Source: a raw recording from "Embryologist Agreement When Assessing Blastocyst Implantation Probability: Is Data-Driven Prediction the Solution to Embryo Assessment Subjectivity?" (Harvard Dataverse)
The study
Each recording follows one human IVF embryo in a microwell. Embryologists and a model graded the videos for implantation probability, and three embryologists gave Gardner scores. There are no treatment or control groups; this embryo's grades and outcome are not given.

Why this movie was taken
It is one recording of the collection, not chosen for what it shows, so it may be uneventful. It shows one living embryo in a time-lapse incubator (EmbryoScope-type, inferred). Grey is label-free transmitted light at a single focal plane, so parts out of focus may be missed; the large ring is the well wall. 467 frames, about 15.3 min apart (slightly uneven), run from 0.8 h to 119.5 h on the instrument's clock (zero inferred to be insemination); frame 100 = 26.0 h, 200 = 51.5 h, 300 = 76.8 h, 400 = 102.7 h. Pixel size, insemination method and culture conditions are unknown; no stimulus is recorded. Corner labels are blanked, the image is shrunk and not registered, and a final part with no embryo in view was cut. Abrupt whole-field changes in position, focus or brightness are probably instrument or dish handling.

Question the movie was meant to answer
How does this embryo's appearance change over the recording, and when does each visible change occur?

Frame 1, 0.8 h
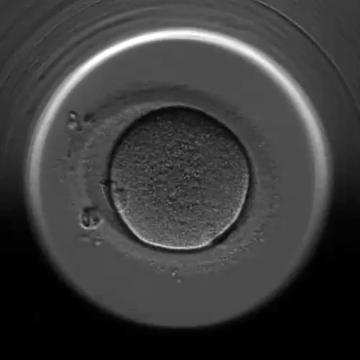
The system is a single human egg at the very start of development, a large cell packed with maternal mRNA, proteins and mitochondria and enclosed by the zona pellucida, a glycoprotein coat. In human eggs generally, the sperm's PLCζ triggers calcium oscillations that release the egg from metaphase II arrest. The egg then extrudes a second polar body, forms two pronuclei and cleaves without growing, running on maternal stores until its own genome takes over around the 4- to 8-cell stage. Compaction and a fluid-filled blastocyst normally follow by about day 5. This recording tests whether, and when, this embryo passes those steps.

At 0.8 h it is still one undivided cell, with evenly granular cytoplasm and no pronuclei visible, as expected this early; fertilization itself cannot be confirmed yet. The zona's inside is oval, so the round egg lies close to it around most of its edge but leaves a wider perivitelline crescent on one side, roughly a seventh of the egg's diameter. A small curved outline on the egg's surface within that crescent may be the first polar body, but one focal plane cannot settle that. A few clumps, probably leftover cumulus-corona cells, cling near the outer zona. So thorough a stripping within an hour of insemination suggests ICSI, though the method is not recorded.

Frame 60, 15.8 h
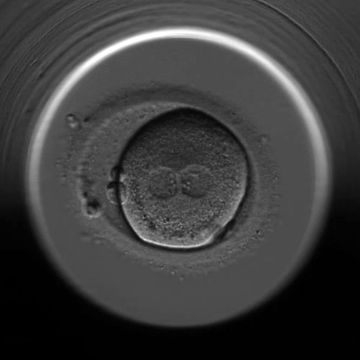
The egg has been fertilized and is now a two-pronuclear zygote, with the parental genomes side by side but still in separate envelopes. A second small body appears beside the one already on the egg's surface between about 1.8 and 2.3 h, while the egg retracts slightly and its perivitelline space widens. The two are most likely the first and second polar bodies, suggesting meiosis II finished about then, although fragmentation of the first body could look similar.

Faint pronuclear outlines appear near the middle by 6.9 h, and by 7.4 h two separate pronuclei are clear. They abut by 10.7 h, enlarge somewhat, and by 15.8 h have moved together toward the cell centre. In human zygotes generally, sperm-centrosome microtubules and dynein bring pronuclei together. Nucleolar precursor bodies cluster largely near their interface, consistent with known chromatin polarization before mitosis. Coarse granules meanwhile gather centrally in the first hours, leaving a clearer cortex, then shift to an arc near the lower cortex as the pronuclei grow, probably reflecting cytoskeleton-driven organelle redistribution. Both envelopes remain intact, so first mitosis has not begun.

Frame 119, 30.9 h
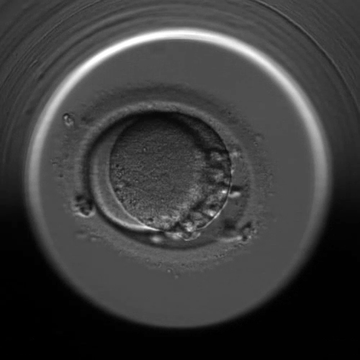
The zygote has gone through first mitosis and is now an early cleavage embryo, probably two cells with fragments. Both pronuclei are still intact at 19.1 h and gone by 19.6 h. The peripheral granule arc then disperses and the cell rounds up, consistent with CDK1-driven mitotic entry and cytoskeletal remodelling.

Cleavage follows about two and a half hours later. The zygote draws in from the zona and distorts at 21.9-22.2 h, its surface blebs heavily on one side by 22.4 h, and by 22.9-23.2 h it is divided into large overlapping lobes. That fits actomyosin constriction with an unstable cortex. A third, smaller lobe bulges on the blebbing side until about 24 h, but by 24.5-25.5 h only a cluster of small bodies remains there, so it was more likely a cortical bulge that fragmented or was drawn back than a third daughter cell.

By 25.8 h the large lobes have rounded into two broad overlapping profiles, probably two blastomeres stacked along the optical axis; a hidden third cell is not excluded. Small bodies persist along one margin through 30.9 h; most are probably anucleate cytoplasmic fragments, perhaps with displaced polar bodies among them. No clear nuclei are resolved and no further cleavage is evident, consistent with the long second cycle known in human embryos.

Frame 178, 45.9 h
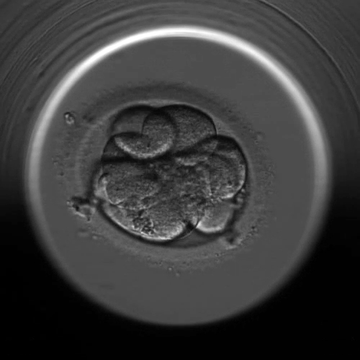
The embryo has gone through second and third cleavage, dividing its fixed volume into smaller blastomeres. The second round begins at about 32.4 h, and by 33.4 h the embryo shows probably four cells, two of them overlapping. Reaching that number in one round favours two cells at 30.9 h and weakens the three-way-division alternative. The arrangement then changes little through 40.8 h, an interphase in which DNA replication probably occurs.

Division resumes slightly out of step. The overlapping pair rounds up and furrows at about 43.1 h and is replaced by smaller profiles by 43.3 h, while two large cells persist. Those in turn appear divided by about 43.9 h. Through 45.9 h the daughters shift and settle, leaving roughly seven or eight profiles. So the whole round takes only about an hour, a small spread since blastomeres enter mitosis individually. Eight cells now would be early (about 55 h on average in one series, PMC12652751), and without resolved nuclei some profiles could be large fragments. Smaller fragments now lie in clefts between cells as well as at the margin. The boundaries remain distinct, so compaction has not begun; genome activation is expected around now but is invisible here.

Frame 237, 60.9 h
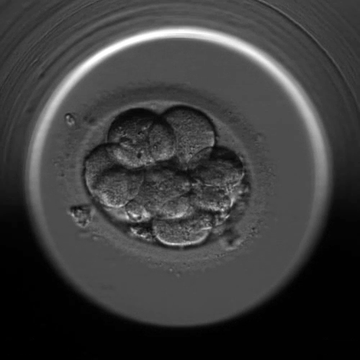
The embryo settles after its third round of cleavage, pauses, then starts a fourth. By 48.4 h the blastomeres have shifted against one another, with one bulging out at the side, probably as daughter cells round up and settle after division. About eight cells then hold nearly the same arrangement through 55.8 h, probably an interphase in which DNA is copied.

The pause ends at 56.1-56.6 h, when new furrows cross the large profile on the side bearing most fragments and a cell near the lower margin changes shape abruptly. By 57.8 h several smaller profiles occupy that region, and cells keep shifting through 60.9 h, when the opposite side shows two overlapping profiles. Roughly ten or more cells seem likely, though overlap and fragments prevent an exact count. About 13 h between the two bursts fits one cell cycle and supports most profiles at 45.9 h being true blastomeres.

Cells remain rounded with deep clefts: compaction has not begun, probably because tension at their outer surfaces has not yet risen enough to pull them together. Fragments persist, mostly marginal.

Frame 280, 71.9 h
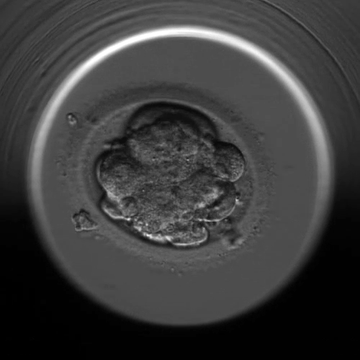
The embryo completes much of its fourth cleavage round and begins compacting, turning from a cluster of separate cells into a cohesive mass. Between 61.4 and 61.9 h several large blastomeres are replaced by smaller profiles in another burst of division, leaving clearly more than ten cells, but overlap prevents a count. The arrangement changes only gradually until 66.0-66.5 h, when cells shift and the mass pulls away from the zona on one side. At 68.3 h some still bulge as rounded cells. By 70.1 h boundaries in the centre have largely blurred, and they remain so at 71.9 h, arguing against a brief focus change.

Compaction is partial: several rounded lobes protrude, perhaps cells in or near mitosis, or cells not yet integrated. Fragments remain at the lower margin. This onset is early; one time-lapse series of human blastocysts put the start of compaction at about 89 h on average (PMC12477988).

In human embryos, rising actomyosin tension at the outer, cell-medium surface is thought to drive compaction, while cadherin contacts hold cells together. Polarization probably accompanies this, but is invisible here. No cavity is visible.

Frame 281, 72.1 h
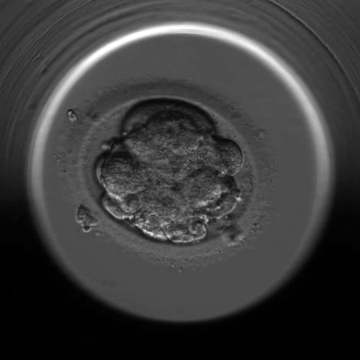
The embryo remains a partly compacted mass, with no clear division, further compaction or cavity formation in this single interval of about 15 minutes. The central cell boundaries are still blurred, and the same rounded lobes protrude around the mass. Their persistence weakly favours cells not yet integrated over cells briefly rounded for mitosis, but one frame is too short to decide.

The broad domed lobe against the zona looks slightly wider, and fragments along the opposite margin are outlined differently. Blastomeres may be adjusting their shape as cortical tension and cell contacts change, but the whole well shifts in the same interval and a small change in focal plane could produce much of this. The dome's pale rim is probably an overlapping, out-of-focus cell rather than fluid, since blastocoel formation normally needs a sealed outer epithelium, which is not evident here.

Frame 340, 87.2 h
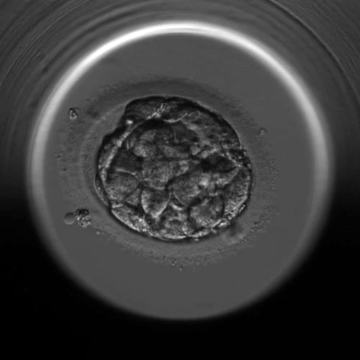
The embryo completes compaction, then apparently begins turning into a blastocyst. First it loosens briefly: at 73.3-73.9 h several cells round up and clefts reopen between them, then the centre blurs again by about 74.3 h, perhaps as some cells divide or cortical tension fluctuates. Between 74.7 and 79.8 h the protruding lobes are progressively drawn in, and by 82.1 h nearly all have merged into a smooth mass with blurred boundaries. This supports most lobes being late-integrating cells, pulled in by outer-surface tension and held by cadherin contacts. Fragments become less obvious, perhaps covered or absorbed, although a few small bodies stay outside the mass.

From 83.3-84.1 h many small cell outlines reappear, and by 87.2 h flattened cells line much of the edge around angular inner cells and pockets. The embryo has also enlarged to occupy more of the zona. A smooth outline plus enlargement favours fluid accumulating between cells over simple decompaction, though division or focus may sharpen some borders. In mammalian embryos generally, outer trophectoderm seals with tight junctions, and Na+/K+-ATPase-driven ion transport draws water inward. No single dominant cavity is evident, so this is probably early cavitation, well ahead of the roughly 100 h average in one human series (PMC12477988).

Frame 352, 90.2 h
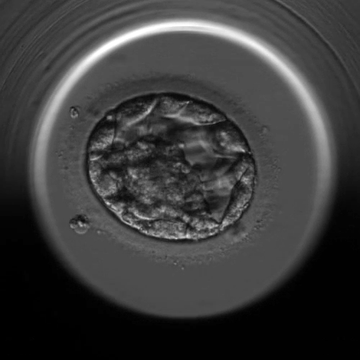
The embryo is now an early blastocyst: fluid pockets between its cells are apparently merging into a larger blastocoel, which supports early cavitation over decompaction at 87.2 h. The indented side fills out by about 88.2 h, and by 88.7 h the embryo meets the zona almost all around. Clear spaces appear at 87.7-88.2 h between the outer layer and the central cells, shift through 89.2 h, then join by 89.7-90.2 h into a broad, eccentric clear region, still crossed by thin cell borders.

In mouse embryos, pressurized fluid opens many microlumens that coarsen into one cavity as contractility and adhesion differences direct flow; similar physics is probable here. Smooth enlargement without visible collapse suggests the outer epithelium is holding fluid. Its cells are lengthening along the zona, probably as trophectoderm stretched by that fluid. The granular cells gathered opposite the cavity may include the future inner cell mass, but overlying trophectoderm could contribute, so lineage remains unresolved.

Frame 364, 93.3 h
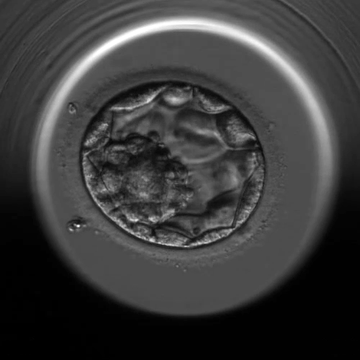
The embryo is now an expanding blastocyst, its trophectoderm pumping in fluid faster than it leaks. Its diameter grows by roughly a tenth in three hours with no visible collapse, which strengthens the case for a sealed epithelium. The zona's rim appears to narrow, as expected if internal pressure stretches it. Trophectoderm cells around the cavity lengthen into thin arcs meeting at sharp inward points, probably junctions under tension.

As fluid opens the space beside it, the granular clump becomes better defined and is confined to one side by 92.2 h. This makes an inner cell mass more likely, though overlying trophectoderm still obscures its membership. A rounded lobe protruding from it at 91.2 h is largely drawn back by 92.2 h, suggesting cell rearrangement. Small spheres on its surface and in the cavity are probably blebs or fragments.

From 92.2 h a smooth curved outline spreads in the cavity, probably an out-of-focus wall cell. A rounded cell in the wall at 93.3 h might be entering mitosis, but no division is visible.

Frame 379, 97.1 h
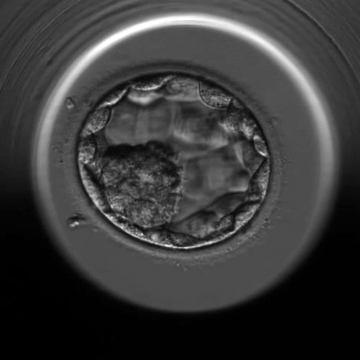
The blastocyst briefly loses part of its cavity fluid, then reseals and expands past its former size. It is still growing at 94.0 h, but within half an hour, by 94.5 h, its diameter has dropped by nearly a tenth, roughly a quarter of its volume if depth shrinks equally. Its outer surface has roughened and the cavity has narrowed around the clump. Such a fast loss fits a transient leak through trophectoderm junctions, driven by internal pressure and cortical contraction. Recovery takes longer, with the former size regained around 96.3-96.6 h, as expected if ion pumping must draw water back in.

One possible trigger is mitosis, which can weaken junctions in mouse trophectoderm. A wall cell that already bulges into the cavity before the collapse rounds up by 95.0 h and appears as two rounded profiles from 95.3 h, probably a division. Its separation follows the collapse, but its mitotic entry may not, so the movie neither supports nor excludes it as the cause.

The granular clump stays on one side and becomes rounder and tighter by 97.1 h, strengthening its identification as inner cell mass. More, smaller cells now seem to line the wall, though their count is uncertain in one plane.

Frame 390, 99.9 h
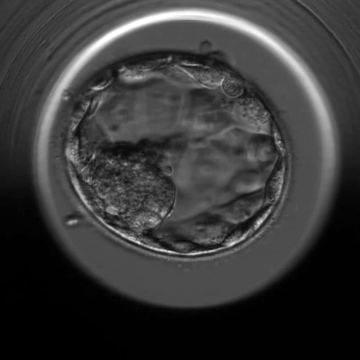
The blastocyst is filling quickly and without visible collapse, so its resealed trophectoderm is again gaining fluid faster than it leaks. Diameter rises by about an eighth in under three hours, implying roughly 40-50% more volume if depth grows equally. The granular clump hardly enlarges, so most of the gain is blastocoel fluid. Plump wall cells flatten into thin arcs and the zona thins, as expected under rising pressure.

The clump becomes more rounded, with a smoother cavity-facing edge by 99.9 h; cohesive contacts probably help hold it together. Small spheres on its surface are probably blebs or fragments.

At 98.9 h a clear dome appears outside the zona; by 99.9 h it is smaller, with a second faint profile beside it. It could be a trophectoderm bleb squeezed through a small gap, perhaps an ICSI puncture, but drifting debris is possible and no breach is resolved, so hatching is unproven. A rounded body in the nearby wall at 99.9 h may be a mitotic cell or a fragment.

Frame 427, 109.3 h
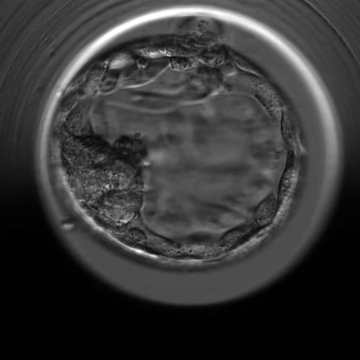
The blastocyst is probably starting to hatch through a small zona gap, with the opening itself still unresolved. Clear domes keep re-forming outside the zona at one site through about 105.6 h, and granular material joins them by 106.1-106.6 h and remains through 109.3 h. This persistence makes drifting debris unlikely. Inside, wall cells bunch and round up beneath the site, and by 107.8 h thin cell borders or folds converge on it. Trophectoderm blebs, and perhaps cell bodies, are probably being squeezed out by cavity pressure; an ICSI puncture would suit so local an exit.

Expansion stalls. Diameter creeps up to about 103.7 h, then slips by about 5% over the next two to three hours while wall cells plump up, so the embryo loses fluid slightly faster than it gains it, perhaps by leaking at the exit site. From about 107.6 h it grows again and passes its earlier size, ending nearly a tenth wider by 109.3 h, perhaps as the zona yields or leakage falls.

The inner cell mass flattens against the wall, with a straighter cavity-facing edge. Its smaller profile at 109.3 h could reflect spreading or rotation rather than cell loss, and the distinct rounded lobe there could be a loosely attached cell.

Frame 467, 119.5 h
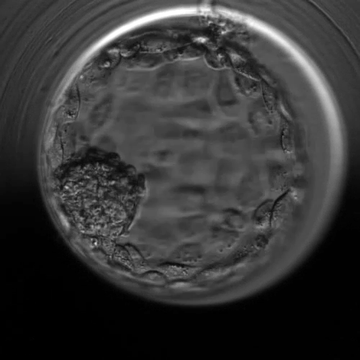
The blastocyst collapses deeply, then refills and ends the recording expanded, with hatching still at an early stage. It goes on growing slightly until about 110.3 h. Then, within one interval of about 15 minutes ending at 111.1 h, its profile shrinks by about a third in width, implying loss of more than half its volume; the trophectoderm peels from the zona and the cavity largely empties. The zona recoils too, by roughly a tenth, showing that it had been stretched elastically. A sudden leak, perhaps at the hatching site, with actomyosin contraction would explain this. A thin process still reaching toward the zona is probably a retraction fibre.

The wall refills the recoiled zona by about 112.1-112.6 h and regains its pre-collapse size by about 114 h, so the epithelium resealed and ion-driven water entry resumed; growth then slows from about 116 h. Flat polygonal trophectoderm cells become visible face-on.

The inner cell mass is broader at 110.1-112.6 h than at 109.3 h, so that smaller profile probably reflected orientation or spreading. It ends rounded and tightly packed, again with a smaller profile; tightening, rotation and cell loss cannot be told apart in one plane.

Outside the zona, granular remnants and a clear vesicle persist through the collapse. Clear domes later re-form at the same place, supporting pressure-driven extrusion, but most of the embryo remains inside at 119.5 h.

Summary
The system is one human embryo that divides a fixed egg volume, then builds a pumping epithelium. Two clear pronuclei by 7.4 h show fertilization; their envelopes are gone by 19.6 h and first cleavage follows at about 22-23 h. It reaches probably four cells at 32.4-33.4 h and seven or eight in a burst at 43.1-43.9 h. Further bursts at about 56-58 h and 61.4-61.9 h take it past ten cells, and it sheds fragments. Compaction begins at 66.0-70.1 h, loosens briefly at about 73.6 h and is nearly complete by 82.1 h; cortical tension and cadherin adhesion are the likely drivers.

Cavitation probably starts at 84-87 h, and pockets join by 90.2 h into a blastocoel beside a likely inner cell mass. Trophectoderm, known in mammals to draw in water by ion transport, then expands the embryo and thins the zona. It collapses slightly by 94.5 h and deeply by 111.1 h, resealing each time, with a slow shrinkage of about 5% between, at 104-107 h. From 98.9 h material appears outside the zona at one site. At 119.5 h the embryo is about 1.7 times the egg's diameter, apparently beginning to hatch.

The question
The movie answers it partly: the stage sequence is clear, but some times and counts are not. Pronuclei (7.4-19.1 h), their loss (by 19.6 h), first cleavage, the division bursts at 43.1-43.9 h and from 56.1 h, central compaction (70.1 h), the joined cavity (90.2 h) and both collapses are well supported. The frames at 0.8, 45.9, 87.2, 97.1 and 119.5 h capture the main forms: egg, cleaving embryo, early cavitation, expanding blastocyst and expanded blastocyst.

Exact cell numbers after 30.9 h, a possible hidden third cell at first cleavage, cavitation onset and the zona opening stay uncertain in one focal plane. Genome activation, polarity, lineage and implantation potential are not shown.

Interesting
1. The second refill is faster in volume, though not shorter. After losing about a tenth of its diameter, the blastocyst needs about 2 h to recover; after losing about a quarter of its mean diameter, it needs nearly 3 h, because it must first refill the recoiled zona and then stretch it again. If depth changes equally, it takes in fluid about four times as fast the second time, only partly explained by its larger surface. Moderately sure. Test by measuring volume in z-stacks, with Na+/K+-ATPase inhibition in donated embryos.

2. Material exits repeatedly at one site, well away from the inner cell mass. A local zona defect, perhaps an ICSI puncture, could channel pressure there. Fairly sure of the site, unsure of the cause. Test with injection records, zona imaging and membrane labelling to separate blebs from cells.

3. Marginal fragments fade as compaction proceeds, although a few stay outside the mass until it expands. They may be absorbed, covered or carried out of focus, while later small spheres may be fragments or new blebs. Low confidence. Test by labelling fragment membranes and DNA before compaction and following them in three dimensions.

